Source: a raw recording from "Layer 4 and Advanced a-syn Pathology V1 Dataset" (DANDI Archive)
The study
Alpha-synuclein preformed fibrils, which seed Lewy-like aggregates, were injected into mouse primary visual cortex (V1). Neuronal calcium was then imaged there in vivo, in layer 4 at 3-6 months and in Thy1-jRGECO1a mice at 11-13 months after injection.

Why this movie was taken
It is one of many runs collected to follow activity at an advanced stage; nobody chose it for what it shows. It is a spontaneous activity run (spont01) in live Thy1-jRGECO1a mouse 1159, 13 months after injection; the file does not say whether this mouse got fibrils or was a control. Two-photon imaging of V1. jRGECO1a is a red calcium indicator in excitatory neurons, shown in grey; it brightens when they fire and does not label aggregates. Left: fluorescence, fixed contrast. Right: same field, dF/F against each pixel's 30th percentile in this clip, 0% (black) to +49% (white); fine speckle is noise, embossed edges are tissue motion. The clip is 59.6 s, 150 frames about 0.4 s apart, each averaging 4 raw frames (10 Hz), from raw frames 160-759 of 3000. Frames are rigidly aligned and smoothed in time and space, so brief events are blurred. Bleaching is not corrected. No stimulus times are given; scale and depth are not recorded.

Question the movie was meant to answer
What spontaneous calcium activity, if any, do neurons in this field show over the minute, where and when, and is it separate or shared between cells?

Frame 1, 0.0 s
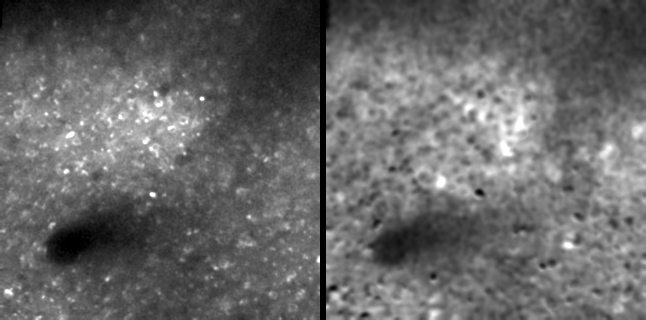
These are excitatory neurons of mouse V1, embedded in a mesh of their own and their neighbours' dendrites and axons (neuropil). When a neuron fires, calcium enters through voltage-gated channels and binds jRGECO1a, which brightens quickly and loses half its signal within about 0.1-0.4 s in mouse V1 (PMC6181368, PMC4846379), so a cell that stays bright for a second or more has probably kept spiking. Several cells appear as rings because the indicator fills the cytoplasm and largely spares the nucleus. Many of the small, solid bright bodies are probably the lysosomal deposits known for jRGECO1a, which respond little to calcium (PMC4846379), though some may be cells or processes. The long dark shape is probably a blood vessel or its shadow. Without a stimulus, cortex normally alternates between quiet and shared activity, and this run asks which neurons join in, and whether they do so together.

The neuropil already sits about 22% above its low reference level. Part of that is probably fluorescence not yet bleached, since jRGECO1a bleaches noticeably in thin axons but little in cell bodies (PMC4846379). An irregular patch at one flank of the soma-rich area stands higher, near 37%, which suggests many processes sharing activity there. A compact spot away from the patch, with no conspicuous resting cell beneath it, is probably one dim neuron firing. The black spot over the brightest body more likely reflects slight tissue displacement than falling calcium.

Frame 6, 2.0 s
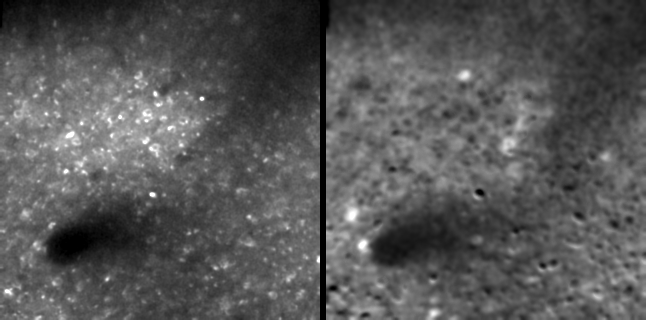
A patch of shared activity subsides and scattered neurons take over. The patch at the flank of the soma-rich area drops from about 37% to 24% above reference within 0.8 s, with most of the surrounding neuropil falling less, from about 22% to 18%, and then only creeping down to 17% by 2.0 s. The abrupt local fall looks like calcium clearing after a joint burst whose start we missed. The slow field-wide slide that follows fits gradual bleaching of thin processes at least as well, so much of the excess still present at 2.0 s need not be activity. The compact spot active at the start fades too.

Individual cells then take turns. One site within the soma-rich area brightens around 0.8-1.2 s and is fading by 2.0 s, when a compact spot appears at the far edge of that area and two more light up beside the end of the dark vessel-like shape. Part of the flank patch also recovers with a ring-like outline, probably a soma around its indicator-poor nucleus. These sites are separated by quiet tissue, so near-coincidence in one frame does not establish coupling. The black spot persists unchanged, consistent with displacement.

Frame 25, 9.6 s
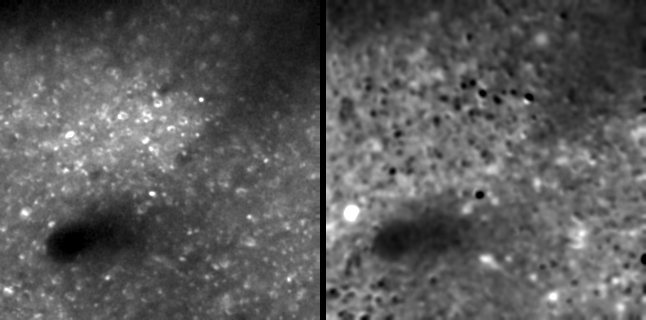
Individual neurons fire in turn, and some fire again, before a looser cluster of sites becomes active. Two nearby somata in the soma-rich area become active together: one is strong by 2.8 s, and both are bright from 3.2 s. The brighter one, whose resting ring fills in, is still fading at 4.4 s when the other has returned to rest, so it probably fired a larger or longer burst. The cell at the far edge of that area, which peaks around 2.4 s, brightens again at 5.6-6.0 s.

The two sites beside the vessel-like shape now come apart: one is active around 5.2 and again around 6.8-7.2 s, the other strongly at 9.6 s after the first has quieted. Their earlier coincidence therefore does not mean they always fire together.

By 8.4 s several sites on the opposite side of the field are active, and some persist at 9.6 s, suggesting partly shared activity. The broader neuropil also rises, peaking near 9.2 s. However, the bright bodies lose about a tenth of their contrast and new dark spots appear over them, so the tissue or focus shifts at the same time and that rise is not clear evidence of a network event.

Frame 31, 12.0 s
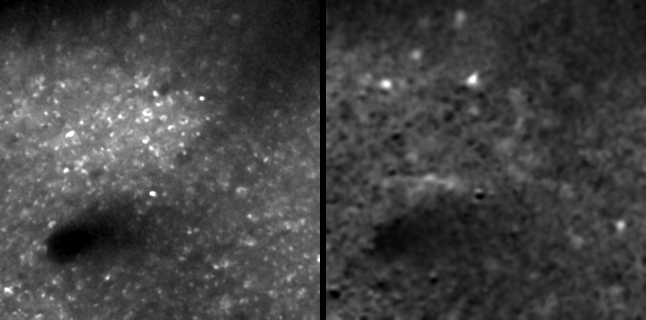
A group of neurons in and just beyond the soma-rich area fires almost together, the clearest shared event so far. Between 10.8 and 11.2 s at least five separated sites there brighten abruptly, and the strongest peak around 11.6 s. The strongest takes on a pointed outline, probably a soma with the base of a dendrite. By 12.0 s two sites remain conspicuous while the others have faded, as calcium clears from different starting levels. Common input or a brief network up-state could recruit them, but 0.4 s sampling cannot give their order.

Activity elsewhere is offset in time. The cell beside the vessel-like shape fades by 10.8 s, while a cell on the opposite side begins rising at 10.4 s, peaks around 10.8-11.2 s and then decays, so it starts before the group.

The neuropil dips at 10.4 s, then rises again by about 5% in the soma-rich area to peak at 11.2 s with the group, and falls by 12.0 s. By then most dark spots have cleared and the bright bodies are back at full contrast, so this rise is better evidence of real shared activity than the one near 9.2 s. The faint band beside the vessel at 12.0 s could be a process or residual motion.

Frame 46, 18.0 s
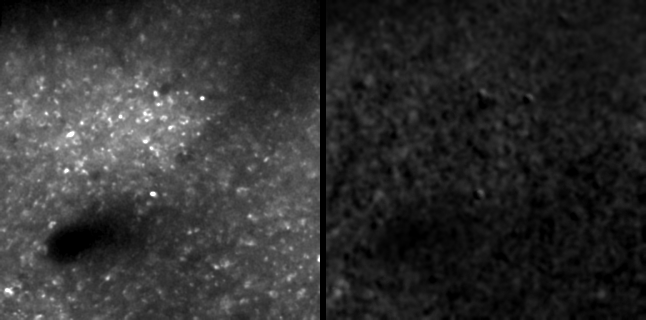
Neurons fire in shifting local groups, then the whole field falls quiet. A wide patch on the flank away from the vessel's dark end builds from about 12.8 s, when one site leads, to about 13.6-14.0 s, and includes one soma with a clear ring. Separate cells brighten at the edge of the soma-rich area and near the field's far corner. The bright bodies lose about a tenth of their contrast and show dark spots near 14.0 s, which means displacement, but a ring around a nucleus looks like real cellular calcium.

Firing then appears around the vessel's dark end: a cell below it is bright at 14.8-15.6 s and fading by 16.0 s, when another just above it lights up and is still visible at 16.8 s. On the flank, the ring-shaped cell is active again at 16.8 s, as is a lower one seen at 12.8 s, so membership changes but some cells rejoin.

By 18.0 s no cell stands out and the neuropil has lost another 6-10% since 16.0 s. This is probably a lull in shared input. The bright bodies dim by only about 2% over the same 2 s, so a loss of brightness or focus explains little of the drop.

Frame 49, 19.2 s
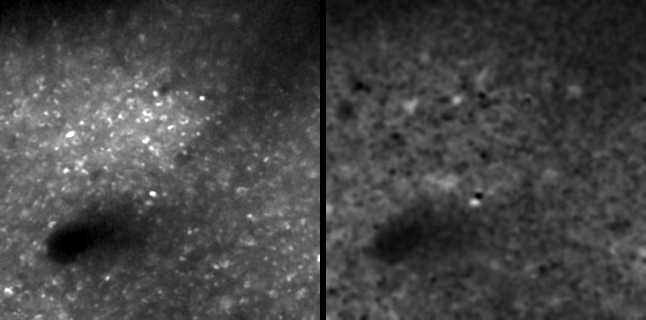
The cortex leaves its lull and enters broad shared activity. One neuron in the soma-rich area leads: it is faintly raised at 18.4 s, when its surroundings are still quiet, peaks at 18.8 s and is fading by 19.2 s. The neuropil rises across the field at 18.8 s and further at 19.2 s, gaining roughly 7-10% over the lull, as more sites join: diffuse patches beside the vessel and beyond the soma-rich area, then a second cell within that area and another well outside it. The early cell need not drive the rest; common input could reach cells at slightly different times.

The bright bodies, which report little calcium, keep their contrast within about 2% as the neuropil gains, which argues against a general gain in brightness. The dark vessel-like shape is no help here, because dim areas are damped in dF/F. The bright body near it does gain a dark-and-bright pair as the neuropil rises, so the tissue is shifting slightly. The mouse may have moved; in other mouse work, movement and arousal often raise V1 activity, but behaviour is not shown here.

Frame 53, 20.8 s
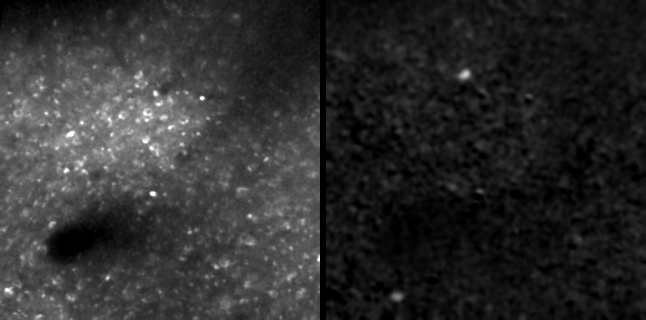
The cortex comes out of its broad active period, with individual neurons still firing as the shared signal decays. The neuropil stays high through 19.6 s, then falls to near its reference by 20.8 s, a pace compatible with indicator decay after many processes stop firing. The tissue shift beside the vessel changes direction and weakens over the same interval, so returning focus could account for part of the fall.

Separate cells peak at different times. The two active cells in the soma-rich area fade by about 20.0 s. Two sites across the vessel from that area are active from 19.6 s: one peaks at 20.0 s and is gone by 20.8 s, while the other persists, probably with more prolonged firing. At the edge of the soma-rich area away from the vessel, one site peaks around 19.6-20.0 s. A neighbour starts at 20.0 s and peaks at 20.4 s while the neuropil is falling, so its firing is not simply a copy of the shared signal.

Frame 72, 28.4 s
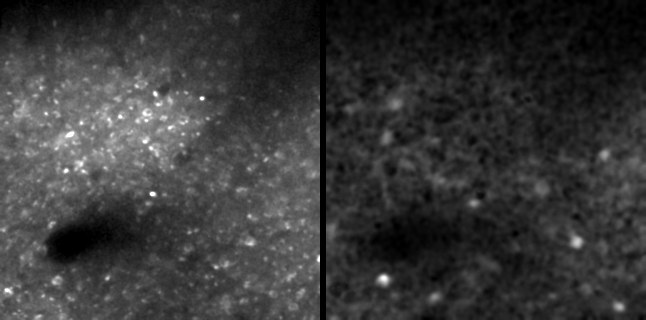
The cortex waxes and wanes in a run of shared swells, each bringing in different neurons. The neuropil gains about 7% by 22.4 s, drops by 24.0 s, gains again by 25.2 s, drops by 26.4 s, and then climbs 9-12% over most of the field by 28.0 s. The cells prominent at 20.8 s have gone quiet by 22.0 s, when one site in the soma-rich area and two on the flank away from the vessel's dark end are active; one flank site is still raised at 23.2 s.

With the second swell, firing appears at opposite margins of the field at 24.8 s. The stronger marginal cell peaks at 25.2 s and is only fading at 26.0 s, so its trace over low neuropil is mostly leftover calcium. A weak cell across the vessel does brighten at 26.0 s as the neuropil falls, so low shared drive does not silence every neuron.

In the third swell many separated cells become active. The brightest, across the vessel from the soma-rich area, is the cell below the vessel's dark end that fired at 15.2 s. It rises at 27.2 s and peaks at 27.6-28.0 s, while a strong flank cell joins at 28.0 s, so recruitment is staggered. Both also brighten in the direct fluorescence, supporting real calcium entry. Common input or an arousal change probably drives these swells, with some tissue shift at the bright body beside the vessel.

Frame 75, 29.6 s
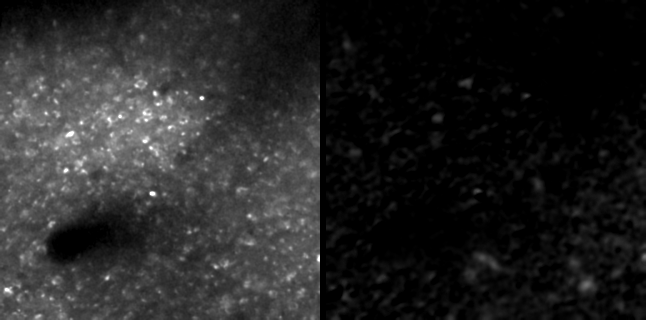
The shared event breaks up: its early cells quiet while others peak late, and then the whole field drops below its usual level. The brightest cell across the vessel and the strong flank cell have both lost most of their signal by 28.8 s. Meanwhile a cell nearer the vessel peaks, and flank neuropil stays high or rises slightly. Another neuron low on the flank peaks only at 29.2 s and is still raised at 29.6 s, as are two small sites in the soma-rich area. Recruitment therefore spreads over about a second, more like neurons answering a common drive at different delays than one synchronous volley.

A curved streak beyond the vessel sharpens from 29.2 s, perhaps an active dendrite or two adjacent cells.

Neuropil calcium probably clears as input wanes, most slowly on the flank. However, much of the drop comes between 29.2 and 29.6 s, field-wide, as the bright-dark pair beside the vessel reverses, so a tissue or focus shift probably exaggerates it.

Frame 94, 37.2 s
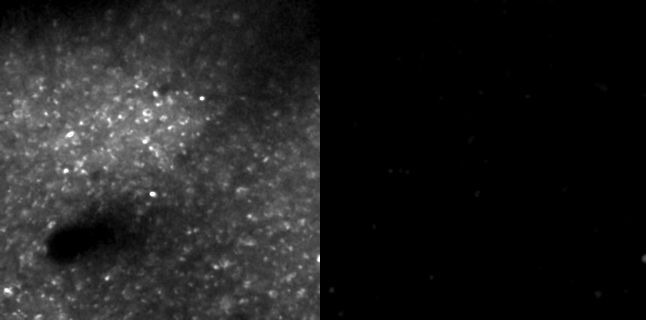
Neurons are recruited on a brief neuropil swell, one keeps firing through the trough that follows, and a second swell ends in another lull. The neuropil gains about 7-10% between 30.0 and 31.2 s, with embossed edges showing some tissue shift. A neuron at the vessel's dark end starts with that swell, is strong at 31.2 s and peaks at 31.6 s, so its brightness at 32.0 s over a low background is already the tail of a shared event; it is quiet by 32.8 s. A cell beyond the soma-rich area starts at 31.6 s and stays high until about 33.2 s. That is far longer than the indicator takes to decay, so it probably kept firing through the trough. A weaker cell in the soma-rich area joins at 32.0 s.

The neuropil is up across the field at 34.4-34.8 s with few standout cells, dips, and is up again at 35.6-36.0 s. Many weakly active processes probably carry this signal, including axons from cells outside the plane, though a focus change could contribute.

By 37.2 s the neuropil has lost about 9-10%, no more than in the fall after 28.8 s. The field goes almost wholly below reference mainly because the neuropil has also been sliding slowly down since the start. The bright bodies keep their contrast, so a loss of brightness is unlikely. The spot left at the flank margin sits on a bright body, so it need not be firing.

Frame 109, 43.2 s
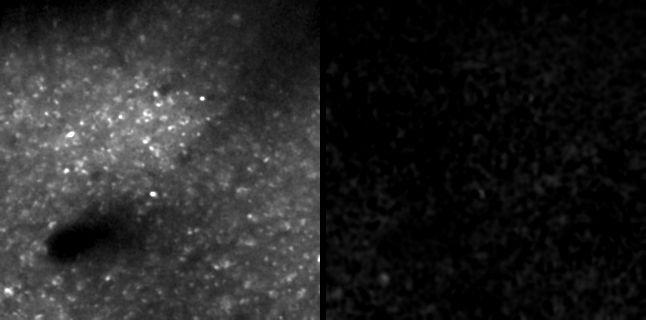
The cortex moves from weak shared activity to firing by a few neurons, then quiets again. The neuropil regains about 9-11% over most of the field by 38.4 s, keeps a patchier excess in and around the soma-rich area at 39.2 s, and is very low by 40.0 s. So rapid a recovery shows that bleaching did not cause the fall at 37.2 s. The bright bodies hold their contrast within a few per cent, which favours changing input.

At 40.0 s, one cell at the soma-rich area's edge stands out weakly against that low background. At 40.8-41.6 s two nearby somata inside the area brighten together, strongest at 41.2 s and visible in direct fluorescence, so calcium entry is likely. They are the same two that fired together at 3.2 s, but this time the one that was weaker then is the stronger. Their neighbours stay mostly quiet. A second joint episode makes chance pairing less likely and suggests that the two share input, though it does not show a direct connection. By 42.4 s both are near reference, while the edge cell, quiet at 41.2 s, is weakly active again.

At 43.2 s no cell fires strongly. Softer soma outlines suggest a focus shift, so the faint residual neuropil signal is weak evidence of activity.

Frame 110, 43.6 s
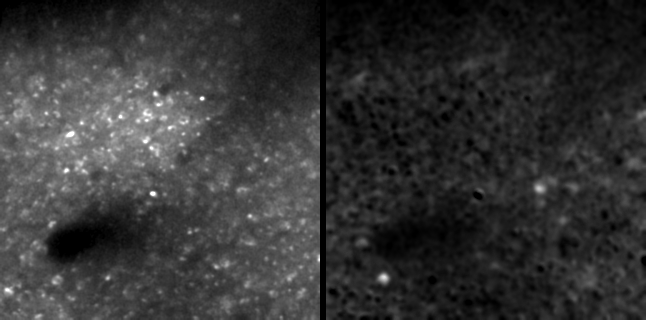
The cortex leaves its lull within 0.4 s: two well-separated neurons become strongly active as the neuropil rises about 6-9% over most of the field. One is the cell below the vessel's dark end that fired at 15.2 s and led the event near 28 s. The other, on the flank away from that end, is the cell nearer the vessel that peaked at 28.8 s. They came about 0.8 s apart then and rise together now, so their relative timing is not fixed. The first cell was only faintly raised at 43.2 s, when the neuropil had also begun to lift, so neither can be said to start first. A few weaker sites surround the flank cell, with more diffuse excess toward the field's margin. A small site at the vessel's dark end is also faintly raised, while the soma-rich area has no standout cell.

Shared input, reaching some cells more strongly or sooner, could explain this pattern. However, many bright bodies, especially in the soma-rich area, turn dark as the neuropil rises, so a tissue or focus shift probably contributes to the broad signal. The two compact cells are better evidence of firing, but their overlap does not show they are connected.

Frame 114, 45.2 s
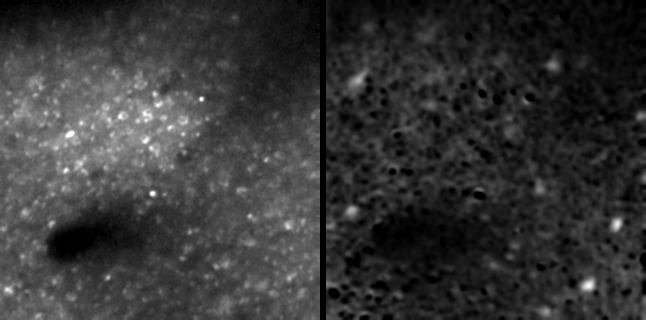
Neurons join the shared event one after another, so it becomes a relay of brief, separate bursts rather than a single volley. The two early cells peak at 44.0 s: the one below the vessel's dark end is gone by 44.8 s, while the flank cell leaves a faint tail. A second flank cell starts at 44.0 s and peaks at 44.4 s, when a cell just above the vessel's dark end also becomes bright. A third flank cell appears abruptly at 44.8 s and stays bright at 45.2 s, as another lower on the flank peaks and a cell beyond the soma-rich area lights up.

The later flank cells lie progressively lower, but a few cells, with others firing far away, do not establish a travelling wave. Drifting common input with different cell thresholds fits as well. Bright bodies in the soma-rich area remain dark from displacement, so its mottled excess says little about firing. The third flank cell also brightens in direct fluorescence, supporting calcium entry.

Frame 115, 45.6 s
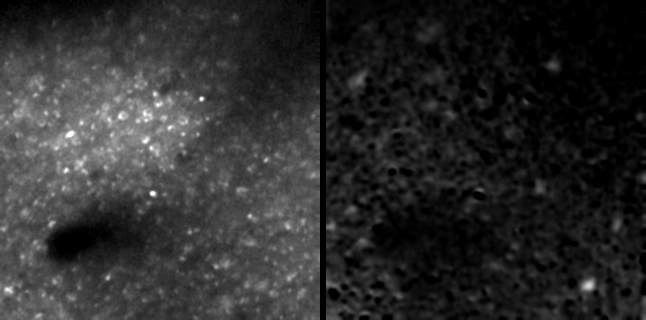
The shared event winds down, leaving one neuron low on the flank as the last strong responder. That neuron was already bright at 45.2 s and has dimmed only slightly, so it probably fired later or longer than the others. It is the same cell that peaked late, at 29.2 s, in the earlier event; in both it peaked about 1.2 s after the cell below the vessel's dark end. Two events are too few to call this a fixed place in a sequence, but its input or its threshold may make it a late joiner. The third flank cell, just above it, drops to a faint trace and dims in direct fluorescence too, as expected if its burst has ended and calcium is clearing. The cell above the vessel's dark end is almost gone.

The neuropil falls by about 2-5% within the same 0.4 s, about as deeply on the flank as anywhere. The dark spots over bright bodies and the bright-dark pair beside the vessel persist, and the bodies have regained little contrast, so tissue returning to position does not easily explain the fall. Waning shared input fits better. The cell beyond the soma-rich area and a few weaker sites still stand out, and their dimming may partly reflect this background drop.

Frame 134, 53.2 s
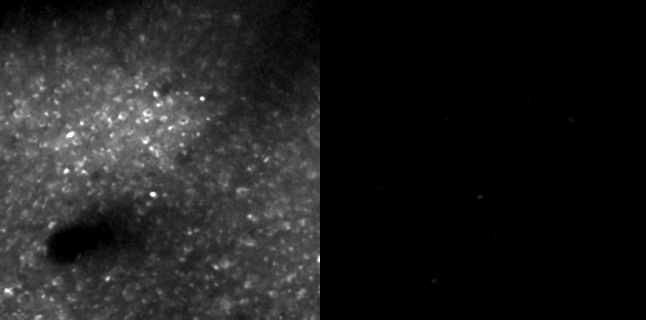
The cortex falls quiet, a small set of neurons fires together, and it then falls quiet again. A cell at the vessel's dark end fires briefly at 46.0 s while the neuropil is dropping, and by 46.8 s only a few flank sites stay faintly raised. The neuropil recovers slightly at 48.0 s, then drops again by 49.6 s. One neuron beyond the soma-rich area starts at 48.4 s and stays lit, almost alone, to 49.6 s. It is the cell that outlasted the neuropil at 32.0-33.6 s, so it has now kept firing through two troughs in shared activity.

By 50.8 s activity returns on both sides of the field. A site at the soma-rich area's margin grows from weak to strong by 52.0 s, while one of its neighbours fades and another becomes bright. The two nearby somata that fired together at 41.2 s are both weakly active, one from 51.2 s and the other joining around 52.0 s. Different flank cells are active at the two times. This turnover, with neuropil rises of modest size at 50.4 and 52.0 s, suggests weak shared input recruiting changing subsets.

At 53.2 s no neuron clearly fires; the remaining specks sit on bright bodies. Repeated recovery argues against bleaching alone as the cause of this lull, and the tissue has been steady since about 47 s, so the neuropil swings since then are probably not mainly a focus change.

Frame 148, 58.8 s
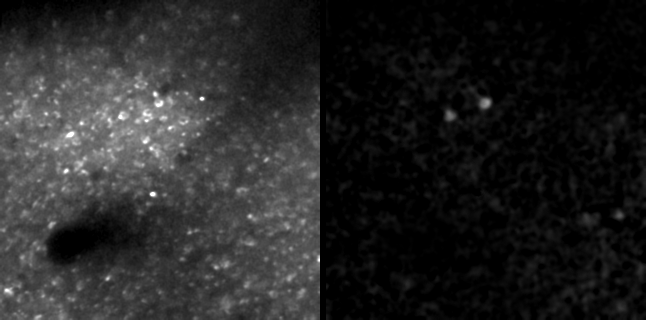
The cortex runs through another brief recruitment, a lull, and a renewed shared event. At 54.0 s the neuropil rises about 7-8% over most of the field, although only the soma-rich side climbs clearly above reference, and one soma there fires with a few distant cells. By 55.2 s that background has gone, yet two neighbours across the vessel are active; one outlasts the other, faintly into 56.0 s, so their bursts or calcium clearance differ. They start around 54.8 s, as the swell is ending, rather than with it.

The field is quiet at 56.8 s and only faintly active near 57.6-58.0 s. By 58.8 s two nearby somata in the soma-rich area are strongly active, with two weaker flank cells and diffuse excess low on the flank. They are the pair that fired together at 3.2 and 41.2 s, and weakly at 52.0 s. One of them fired at 54.0 s without the other, as it did at 32.0 s, so they tend to fire together but need not; strong shared input with some private input would explain it. Both also brighten in direct fluorescence, supporting calcium entry. Softer outlines of the other somata suggest a focus shift, making the broad neuropil rise less certain.

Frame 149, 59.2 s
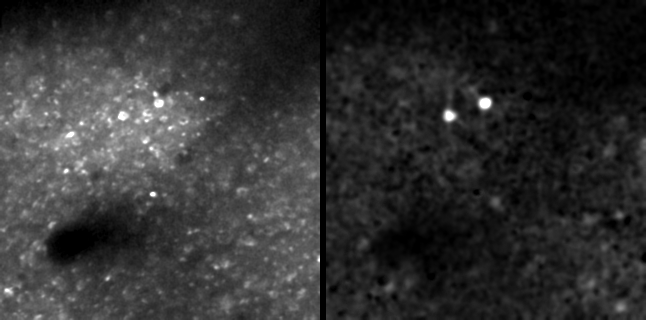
The two nearby neurons in the soma-rich area drive their calcium much higher, while the network around them becomes more broadly active. Both somata go from moderately raised to the top of the dF/F display within 0.4 s, so their true peaks cannot be compared, and their resting rings fill in on direct fluorescence. Continued spiking probably adds calcium faster than it clears, although temporal smoothing stretches the rise. Faint thin extensions leave both cells, perhaps dendrites loaded by the same bursts. Neighbouring somata stay mostly unchanged, so recruitment remains selective.

The neuropil has gained about 10-14% over most of the field since 58.4 s, and about 7% in the far dim corner. The darkness of that corner and of the vessel-like shape in dF/F carries no weight, because dim areas are damped. The bright bodies lose about 6% of their contrast instead of gaining, which rules against a general brightness increase but shows displacement or defocus, so part of the broad rise may be motion. A weak site appears beside the bright body near the vessel and another low on the flank, while the two earlier flank cells do not grow.

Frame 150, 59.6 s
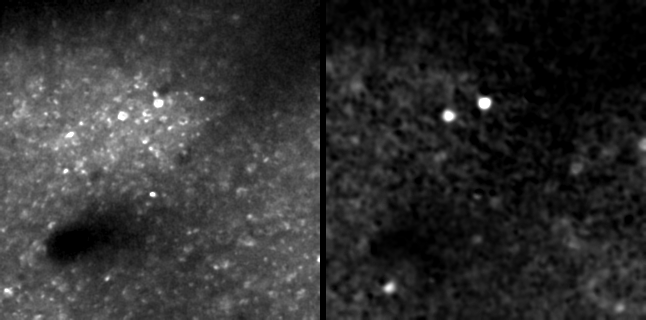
The shared event moves on to other neurons while the two somata in the soma-rich area stay strongly active. Both remain at the top of the display and bright in direct fluorescence. The indicator would lose much of its signal in 0.4 s without new spikes, so they probably kept firing, though clipping and smoothing hide how much. A cell below the vessel's dark end goes from a faint trace to strong, joining about 0.4 s after them. It is a close neighbour of the cell that fired there at 43.6 s, not the same one: that cell's own bright body stays dark beside it, so this is a different member of the local population. A cell at the flank margin brightens and a weak, ring-like one appears inside the flank, while other faint flank sites fade.

The neuropil slips back by a few per cent at most, most clearly between the soma-rich area and the flank, so these late cells are not copying a rising background. The more mottled soma-rich area indicates tissue shift, which may exaggerate that fall. The clip ends mid-event: over the minute, neurons fired both alone and in loose, staggered groups of changing membership, while one pair of somata repeatedly fired together. That favours shared input of differing strength, but cannot prove it.

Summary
Spiking lets calcium into V1 excitatory neurons, and jRGECO1a reports it, losing half its signal in about 0.1-0.4 s (PMC6181368, PMC4846379), so cells bright for longer probably kept firing. Over the minute, the cortex moved through repeated swells in neuropil every 2-4 s, with single cells and loose groups firing mostly on the swells.

The neuropil also slides down by about a fifth. Other runs slide less, and the bright, probably lysosomal bodies keep their contrast, so this is not dimming light; bleaching of thin processes is one explanation. It makes early frames look more active and later lulls deeper than they are.

An active patch clears within 0.8 s of the start. At 3.2 s two nearby somata fire together. At least five sites in and just beyond the soma-rich area brighten at 10.8-11.2 s, with the tissue steady. After a lull at 18.0 s, swells follow at 19.2, 22.4, 25.2 and 27.6-28.8 s, the last recruiting cells over about a second. At 43.6-45.6 s cells again fire in relay. The same two somata fire together at 41.2 s and reach the display ceiling at 59.2-59.6 s, as a cell below the vessel's dark end joins.

Common input or arousal probably drives the shared events. The bright bodies blur by 6-19% near 8.8, 14.0, 44.8 and 59.2 s, so tissue or focus shifts inflate the neuropil there.

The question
Largely answered. Neurons show clear spontaneous activity, both separate and shared. Most is tied to the shared signal: about three quarters of cell peaks fall when the neuropil is above its local trend, which holds about half the time, and the link survives leaving out the blurred periods. Shared firing is clearest at 10.8-11.2 and 27.6-29.2 s, then 43.6-45.2 and 58.8-59.6 s. Separate firing is clearest in one cell beyond the soma-rich area, which stayed active through neuropil troughs at 32.0-33.6 and 48.4-49.6 s, and in a soma that fired without its usual partner at 32.0 and 54.0 s.

Membership and timing change. The cell below the vessel's dark end led a flank cell by about 0.8 s near 28 s but peaked with it at 44.0 s, while a lower flank cell peaked about 1.2 s after it both times. Direct fluorescence supports calcium entry in the strongest cells (28.0, 41.2, 58.8-59.6 s). The clip cannot show coupling, exact firing order, or any effect of fibrils.

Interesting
1. Two nearby somata fired together at 3.2, 41.2 and 58.8-59.6 s, and weakly at 52.0 s, among mostly quiet neighbours, far more in step than time-shifted versions of their own traces. One also fired alone. They probably share strong but not exclusive input; a direct connection is a guess. Tracking both through all 3000 frames, and then paired recording or stimulating one, would test it.

2. Neuropil and somata can separate: neuropil rises with few active cells at 34.8 s, and one cell twice fired on through a trough. In mouse V1, neuropil signals are much more coherent across space than cell signals (PMC5519560), perhaps because they pool many axons whose somata lie outside the plane. Moderately sure; motion-corrected, neuropil-subtracted traces and an axon-targeted indicator would test it.

3. The swells suggest slow recurrence about every 3 s, but over one minute this is no more regular than random slow drift would give. Arousal, anaesthesia, or breathing or vessel movement shifting the tissue could pace them. Low confidence; the full run with pupil, locomotion, breathing and vessel diameter would help.

